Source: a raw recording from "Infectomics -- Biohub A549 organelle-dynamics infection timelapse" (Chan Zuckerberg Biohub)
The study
Live A549 human lung adenocarcinoma cells carrying a fluorescent organelle reporter and a viral-infection biosensor are imaged over time on Mantis, a label-free and light-sheet microscope. With this marker, the archive holds six fields of Zika virus at MOI 5 (well A2) and six uninfected control fields (well A1).

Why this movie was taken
It is one of the Zika-exposed fields in a collection made to follow organelles during infection; it was not chosen for what it shows. Top panel: fluorescence, green = SEC61B (endoplasmic reticulum), magenta = mCherry infection sensor. From general knowledge, not the record, such sensors are anchored in the ER and move to the nucleus once cut by the viral protease. Bottom panel: label-free phase of the same field, one plane. 66 frames, 30 min apart, 3.5 to 36 h after infection by the archive's clock; 0.186 µm per pixel. The fluorescence is a projection that may not span the whole cell depth, with gamma 0.7 and fixed contrast; the brightest parts can saturate. Bleaching, drift and focus are uncorrected. Fields of one well may overlap.

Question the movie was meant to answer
Do the ER marker, the sensor's location and the cells' shape change over this period after Zika virus addition, and if so when and in which cells?

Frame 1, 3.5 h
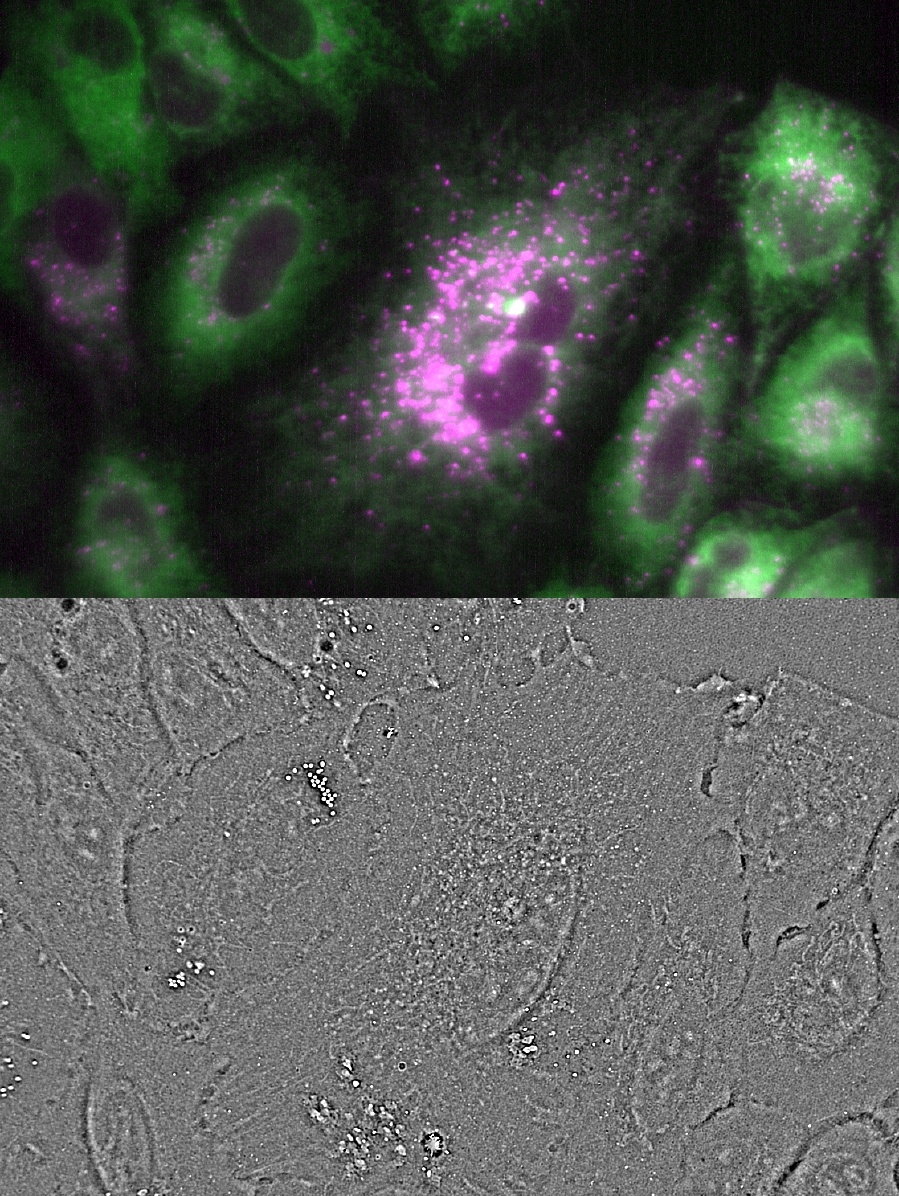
A549 cells are spread as a flat epithelial sheet, and the ER they carry is the organelle Zika virus needs. SEC61B belongs to the translocon that threads new proteins into the ER, so it marks the network running from the nuclear envelope outward. In other work, flaviviruses translate their polyprotein at this membrane, cut it with NS2B-NS3 protease and fold the ER into replication compartments. The sensor should report that protease by releasing mCherry to the nucleus.

At 3.5 h the cells look structurally intact: ER surrounds smooth, oval nuclei, and the phase panel shows flat cells with continuous borders and no rounding. Some refractile granule clusters are probably lipid droplets, while others are probably debris on the dish. Expression varies widely. A very large, thin central cell with two nuclei, or two lobes of one, holds dim, spread-out ER and hundreds of mCherry puncta. These are probably lysosomes or related vesicles, where mCherry resists degradation, rather than intact ER-anchored sensor. One spot beside its nuclei is bright in both markers, perhaps an aggregate of ER protein.

Several nuclei, including this cell's, already carry weak mCherry. Protease output should be minimal this early, so I take it as baseline leakage or out-of-focus signal; infection would have to raise it, cell by cell.

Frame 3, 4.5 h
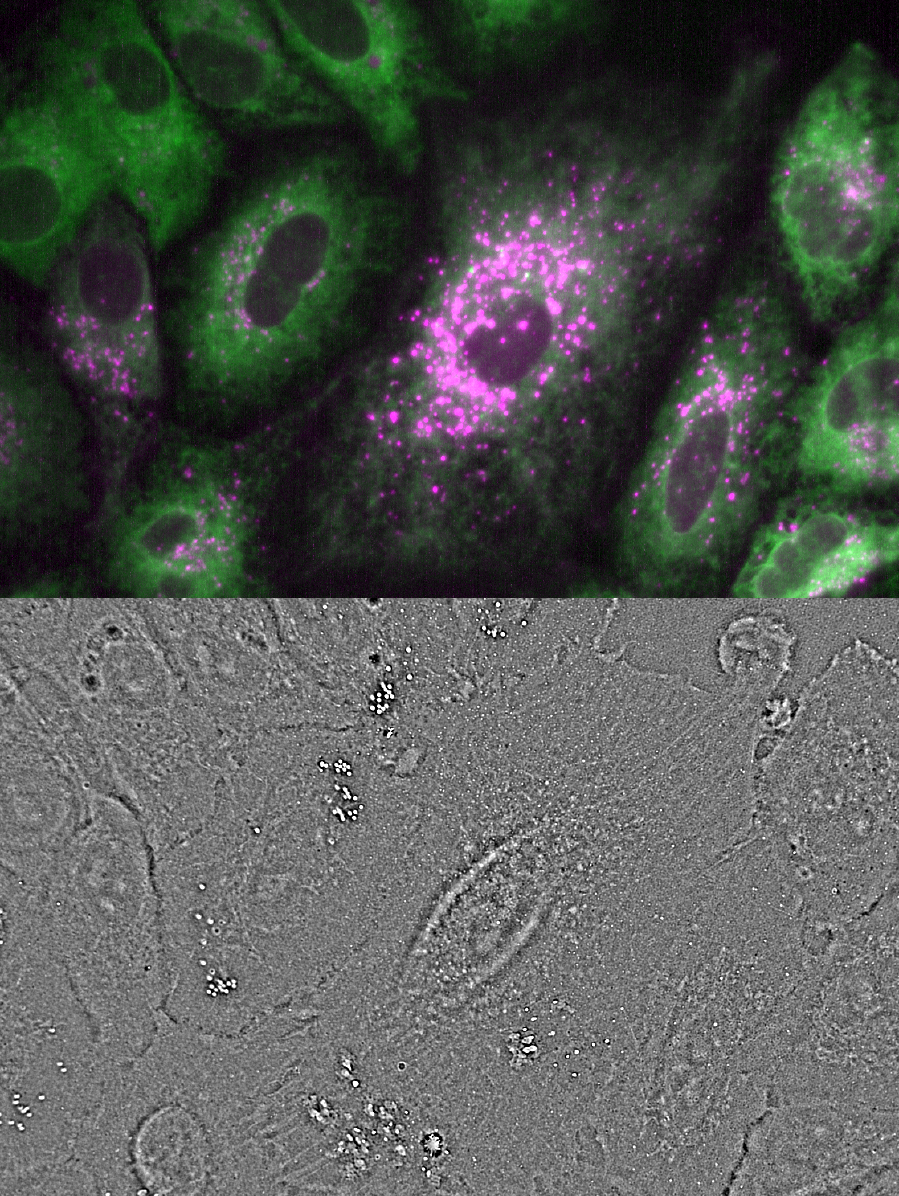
The A549 cells are crawling and reshaping within the sheet, with no sign yet that viral protease is releasing the sensor. Debris stays in place while several cells and their nuclei move by a few micrometres, so this is real motility. The large central cell sends a thin, ER-containing extension toward the open area, where a rounded ruffle or bleb appears at its edge. Its mCherry puncta draw in more tightly around the nucleus, and the phase ridges there sharpen, probably because the cell body is thickening. Dynein-driven transport would gather lysosome-like vesicles in this way, though rearrangement of the whole cell could do the same.

The two nuclear profiles of this cell now appear as one notched profile, so they are lobes or nuclei that turned and overlapped. Its bright two-marker spot has largely gone, by dispersal or by leaving focus. Nuclear mCherry does not clearly rise in any cell, and the ER remains an ordinary network. Its finer mesh at the periphery probably reflects better focus rather than remodelling.

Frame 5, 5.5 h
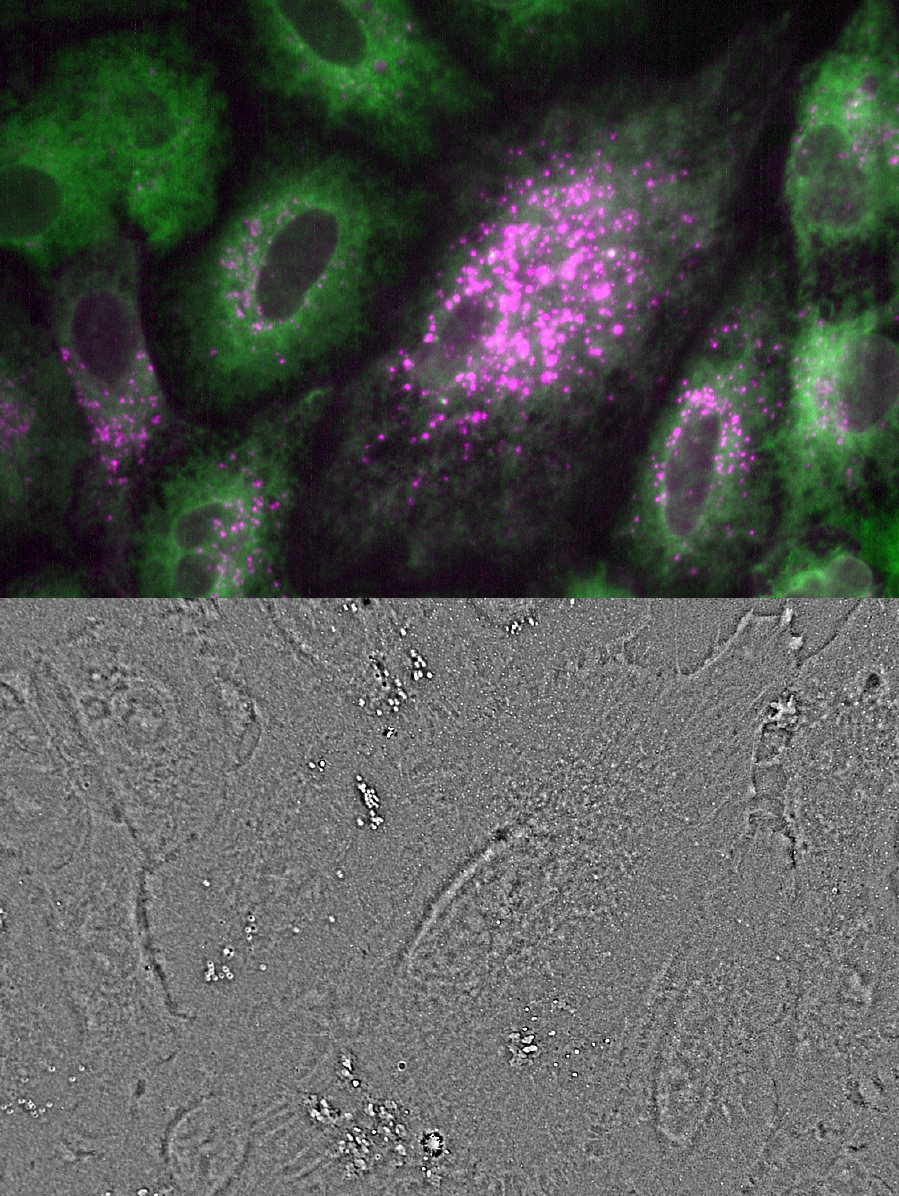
The large central A549 cell is polarising: its mCherry-filled vesicles shift from a ring around the nucleus to a dense field on the side facing the extension. This happens mostly by 5.0 h, and by 5.5 h the visible part of the nucleus lies at the opposite edge of the field. Microtubule motors could carry the vesicles forward, or actomyosin could push the nucleus rearward, as in other migrating cells; overlying vesicles also hide part of the nucleus. One of the two phase ridges fades, so the inward gathering I described at 4.5 h was transient, not lasting compaction. The rounded edge ruffle has also gone, leaving a jagged, still-remodelling border.

Neighbours move too. The small cell below and to the left extends an ER-filled process into the gap between cells, while the elongated cell's puncta gather closer to its nucleus. No nucleus clearly gains mCherry and the ER remains a network, so these movements give no evidence of viral protease activity.

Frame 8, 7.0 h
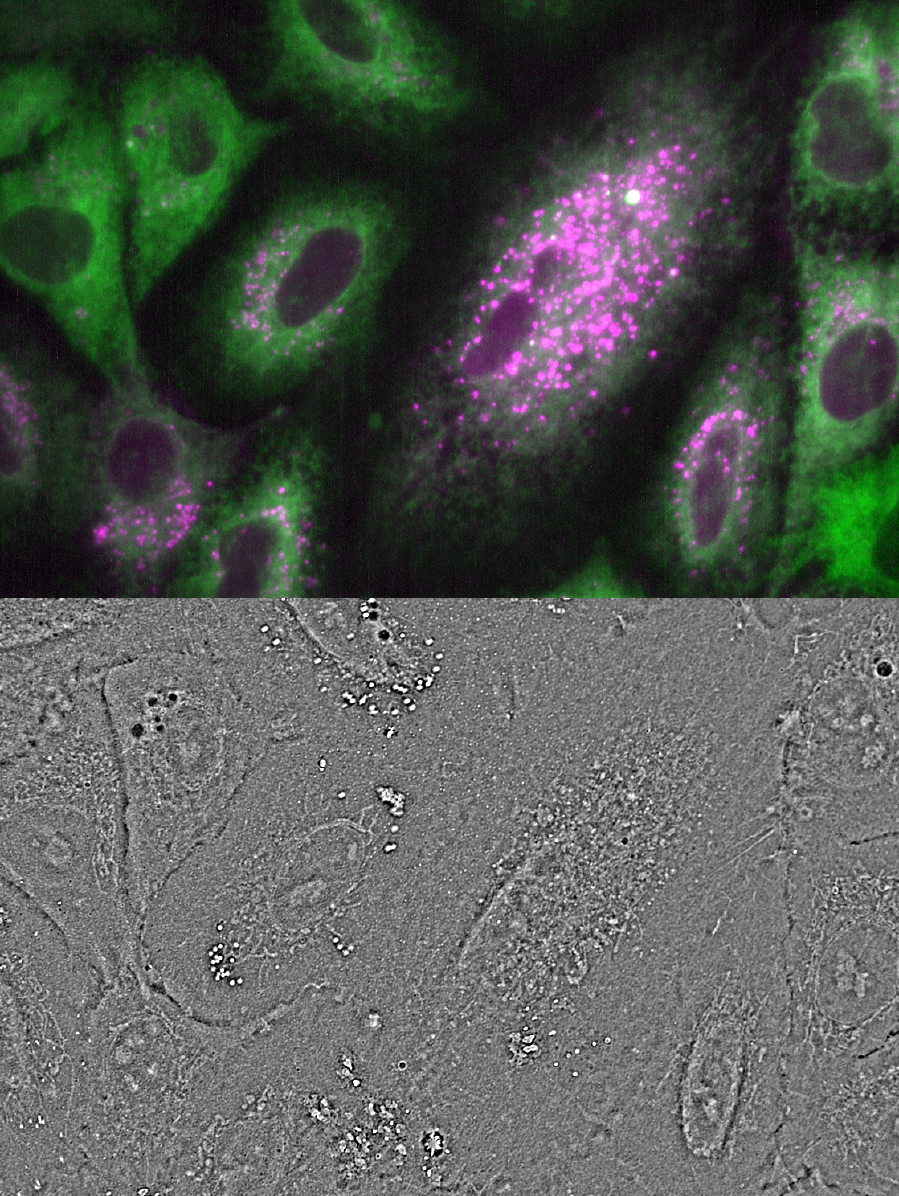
The A549 cells keep rearranging, and the large central cell contracts: its peripheral ER draws in and looks denser around a narrower vesicle field, and its forward extension fades. Actomyosin contraction could be thickening the cell body, which would also fit its coarser phase texture. Its nucleus stays at the rear edge and again shows two or three lobes, so at 5.5 h overlying vesicles were partly hiding it. The spot bright in both markers returns at the front, hazy at 6.5 h and sharp at 7.0 h. It may be the same aggregate coming back into focus, or a new one.

The two ER-bright upper-left cells, overlapping at 5.5 h, resolve into separate cells from 6.0 h, one trailing a tapered tail toward the small puncta-rich cell.

Nuclear mCherry now stands out by contrast in the central cell and the right-hand neighbour. In the central cell its level is no higher than at 4.5 h, and nuclei and nucleoli sharpen at the same time, so reduced ER and vesicle haze is the likelier reason and this is no sign of protease cleavage. The ER shows no obvious remodelling beyond these shape changes.

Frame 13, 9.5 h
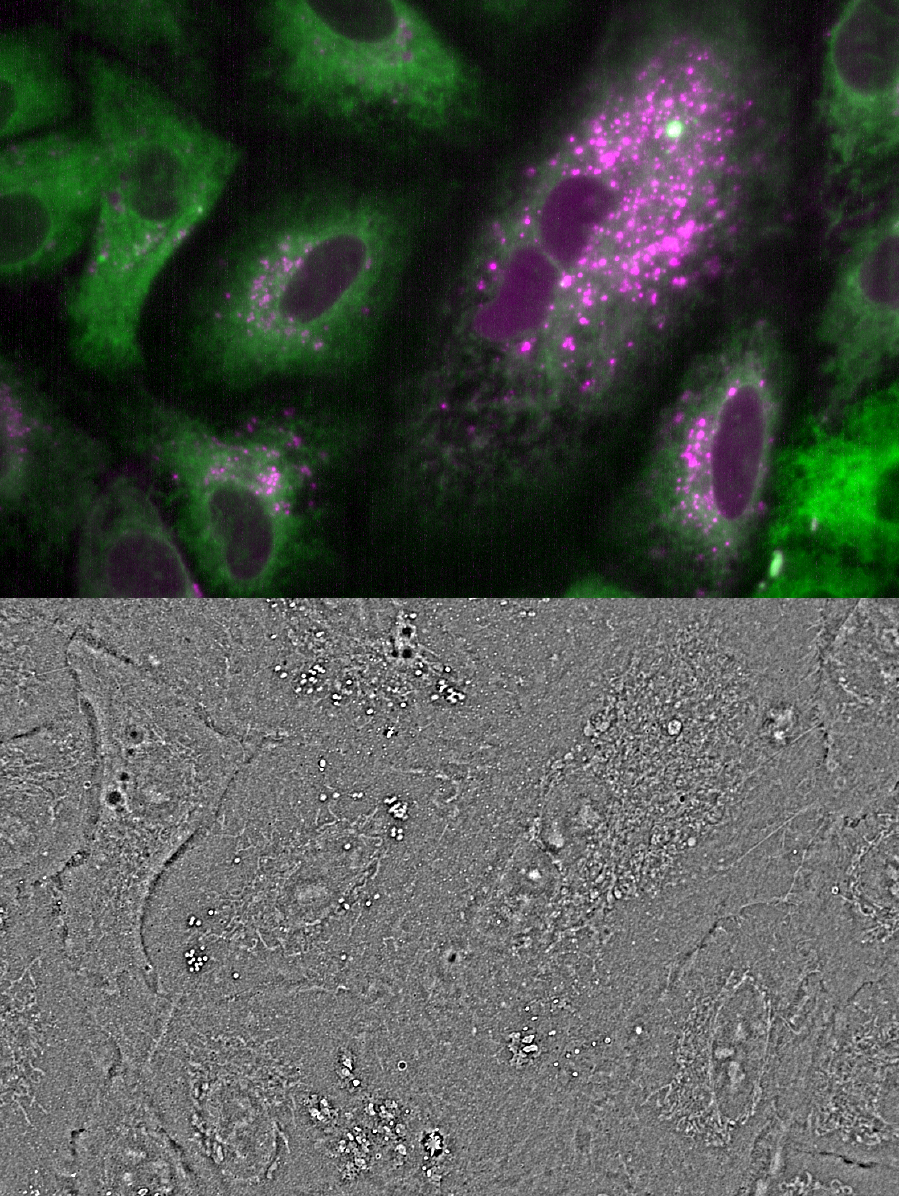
The central A549 cell moves forward and spreads out its nuclear region: its vesicles clear from over the nuclei, both nuclei broaden, and the vesicle field stays ahead of them. A thin ER-bright seam now separates the two, favouring a binucleate cell over the single lobed nucleus I suggested at 4.5 h. The two-marker spot persists and travels with the vesicles, and a refractile body matches it in phase, so it is a discrete structure, probably an aggregate or a large lysosome-like body.

The elongated neighbour also flattens. Its phase ridges fade, its nucleus widens, and puncta that ringed it gather on one side. The upper-left cell thins its tail by 8.0 h and retracts it by about 9.0 h, while the puncta-rich cell it had reached moves away to the edge of the field.

Nuclear mCherry looks smoother and clearer in both puncta-rich cells, but in the central cell its level falls by about a quarter from 7.0 h, as expected when overlying ER and vesicles thin out. The ER shows no collapse or dense perinuclear mass, so infection remains undemonstrated.

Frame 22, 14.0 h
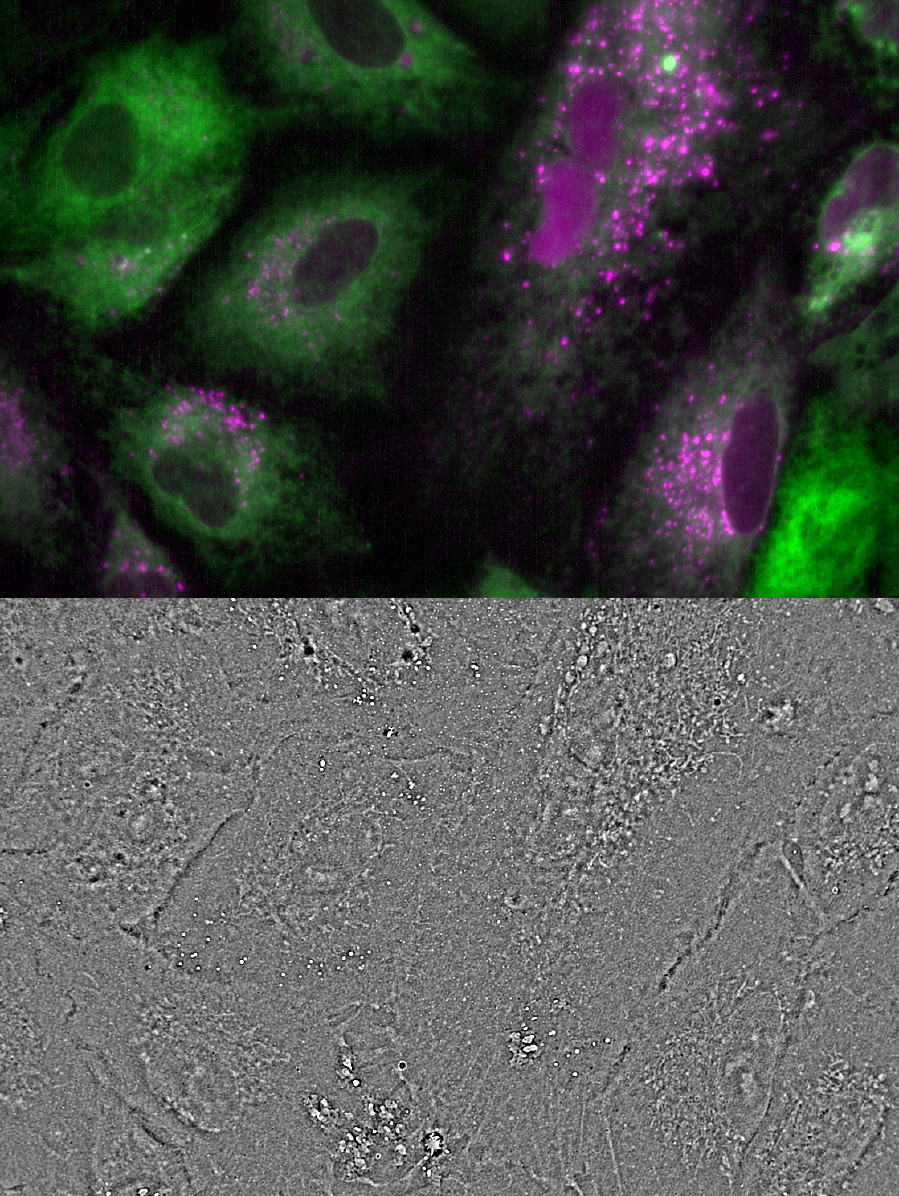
The central A549 cell gives the first plausible sign of sensor release. Its rear nucleus fades among overlying vesicles at 11.5 h, then from 12.5 to 14.0 h gains mCherry until it outshines the cytoplasm around it, at about twice its 9.5 h level; the front nucleus lags. Cleared ER haze would not brighten a nucleus, so protease cleavage is now likelier, but the nuclei also narrow and may have thickened, concentrating leaked mCherry. The elongated neighbour shows no matching rise; its puncta and ER simply spread outward.

An ER-bright right-hand neighbour divides. At 10.0 h its nuclear envelope is gone and chromosomes form a dark plate free of ER; by 10.5 h two daughters stand apart, and by 11.0 h both have ER-rimmed nuclei with little mCherry. The upper daughter slips out of view. The lower one carries, by 12.5–14.0 h, a dense ER mass against an indented nucleus in which mCherry slowly rises. Flavivirus replication sites can look like this, but so can ER gathering in a small, squeezed cell just out of mitosis.

The upper-left cells slide over one another. In the oval-nucleus cell beside them, refractile clusters break into scattered granules, probably lipid droplets dispersing; whether virus drives this is unknown. Other cells keep an ordinary ER network.

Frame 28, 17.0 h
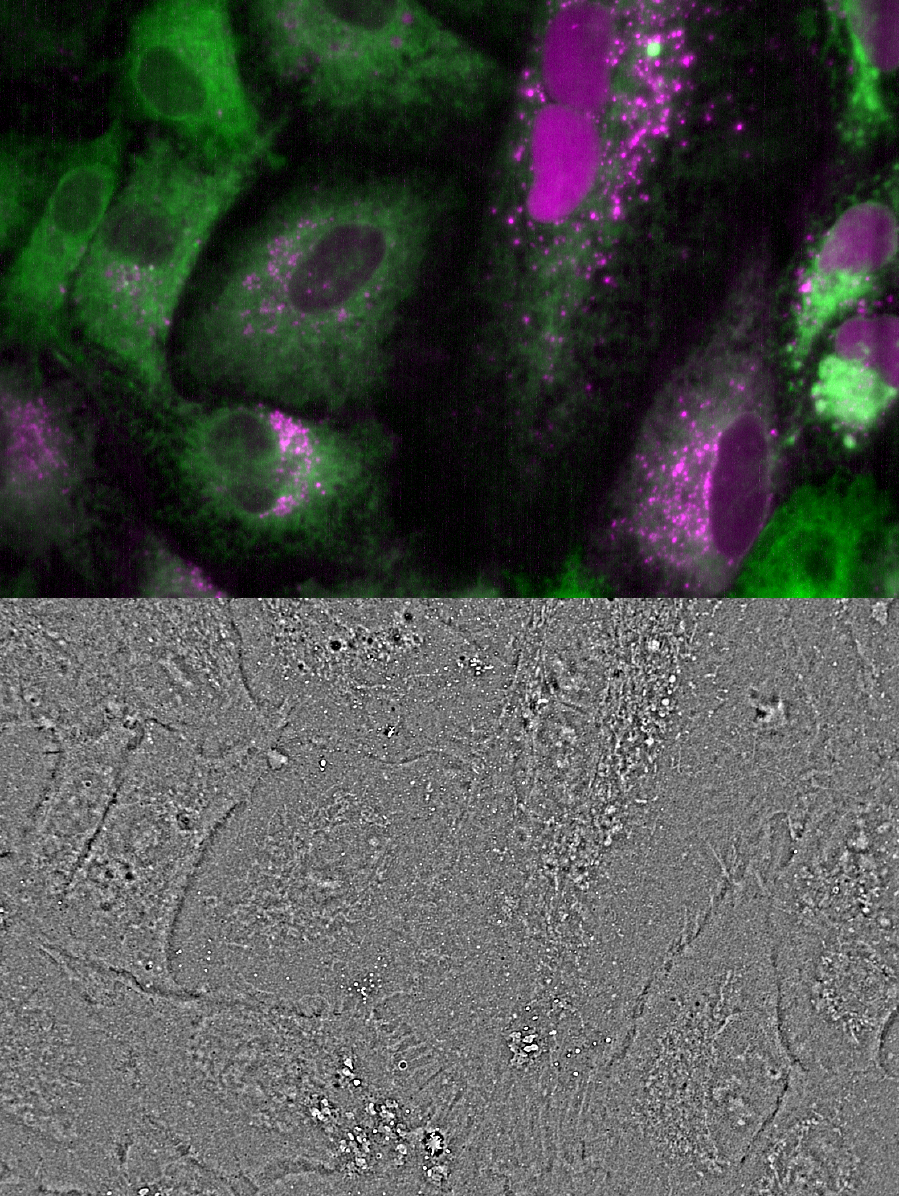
Sensor release now looks real in the central A549 cell. Both nuclei keep gaining mCherry through 17.0 h while widening rather than narrowing, which weakens the concentration-by-thickening explanation I offered at 14.0 h. Viral protease cutting the sensor faster than freed mCherry is lost would do this, though a failing nuclear barrier or stress remains possible.

The small right-hand cell keeps its dense ER mass and its nucleus also brightens. A second such cell enters beside it at about 16.0 h, its lumpy ER mass pressed against an mCherry-positive nucleus. ER condensation paired with nuclear sensor fits flavivirus replication compartments, and persistence over hours makes transient squeezing less likely. The central cell lacks such a mass, so the two readouts need not coincide.

One upper-left cell divides: it retracts by 15.5 h, forms two rounded daughters at 16.0 h, and these respread with mCherry-poor nuclei by 17.0 h. The elongated neighbour's nucleus stays dim, so any infection is uneven between cells.

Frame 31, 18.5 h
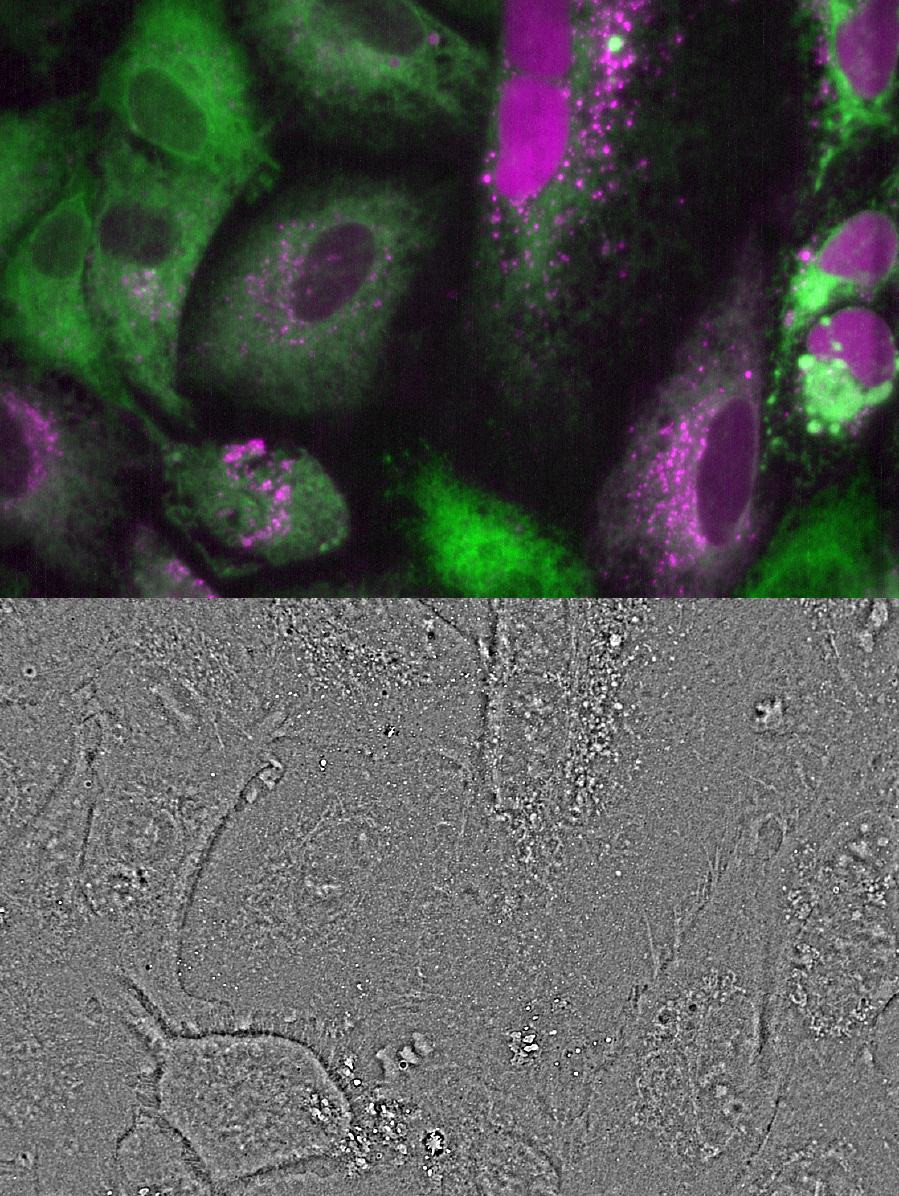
The small right-hand A549 cell that arrived last is remodelling its ER further: by 18.0 h its lumpy SEC61B mass has rounded into smooth globules, and by 18.5 h some lie over its notched, mCherry-positive nucleus. Membrane packing into whorls or replication compartments could do this, as could overexpressed SEC61B or ER stress. The cell above keeps its compact mass, and its nuclear sensor still climbs. Above both, a further cell comes into view from 17.5 to 18.5 h with coarse ER strands around a nucleus that already holds moderate mCherry. The central cell's two nuclei stay very bright and gain only slightly, as the cell shifts away and its vesicle field shortens behind it. Their signal is still below the display limit, so the slowing is real: freed mCherry is probably nearing balance between release and loss.

The small puncta-rich lower-left cell rounds abruptly. It still has a clear, mCherry-poor nucleus at 18.0 h; by 18.5 h its edge has retracted into a thick, refractile border, the nuclear outline is gone and its vesicles have clustered. Mitotic entry is likeliest, but injury-driven contraction is possible; its fate should decide.

An ER-rich, mCherry-poor cell crawls into the lower gap. The elongated neighbour and upper-left cells keep dim nuclei, so sensor release remains patchy.

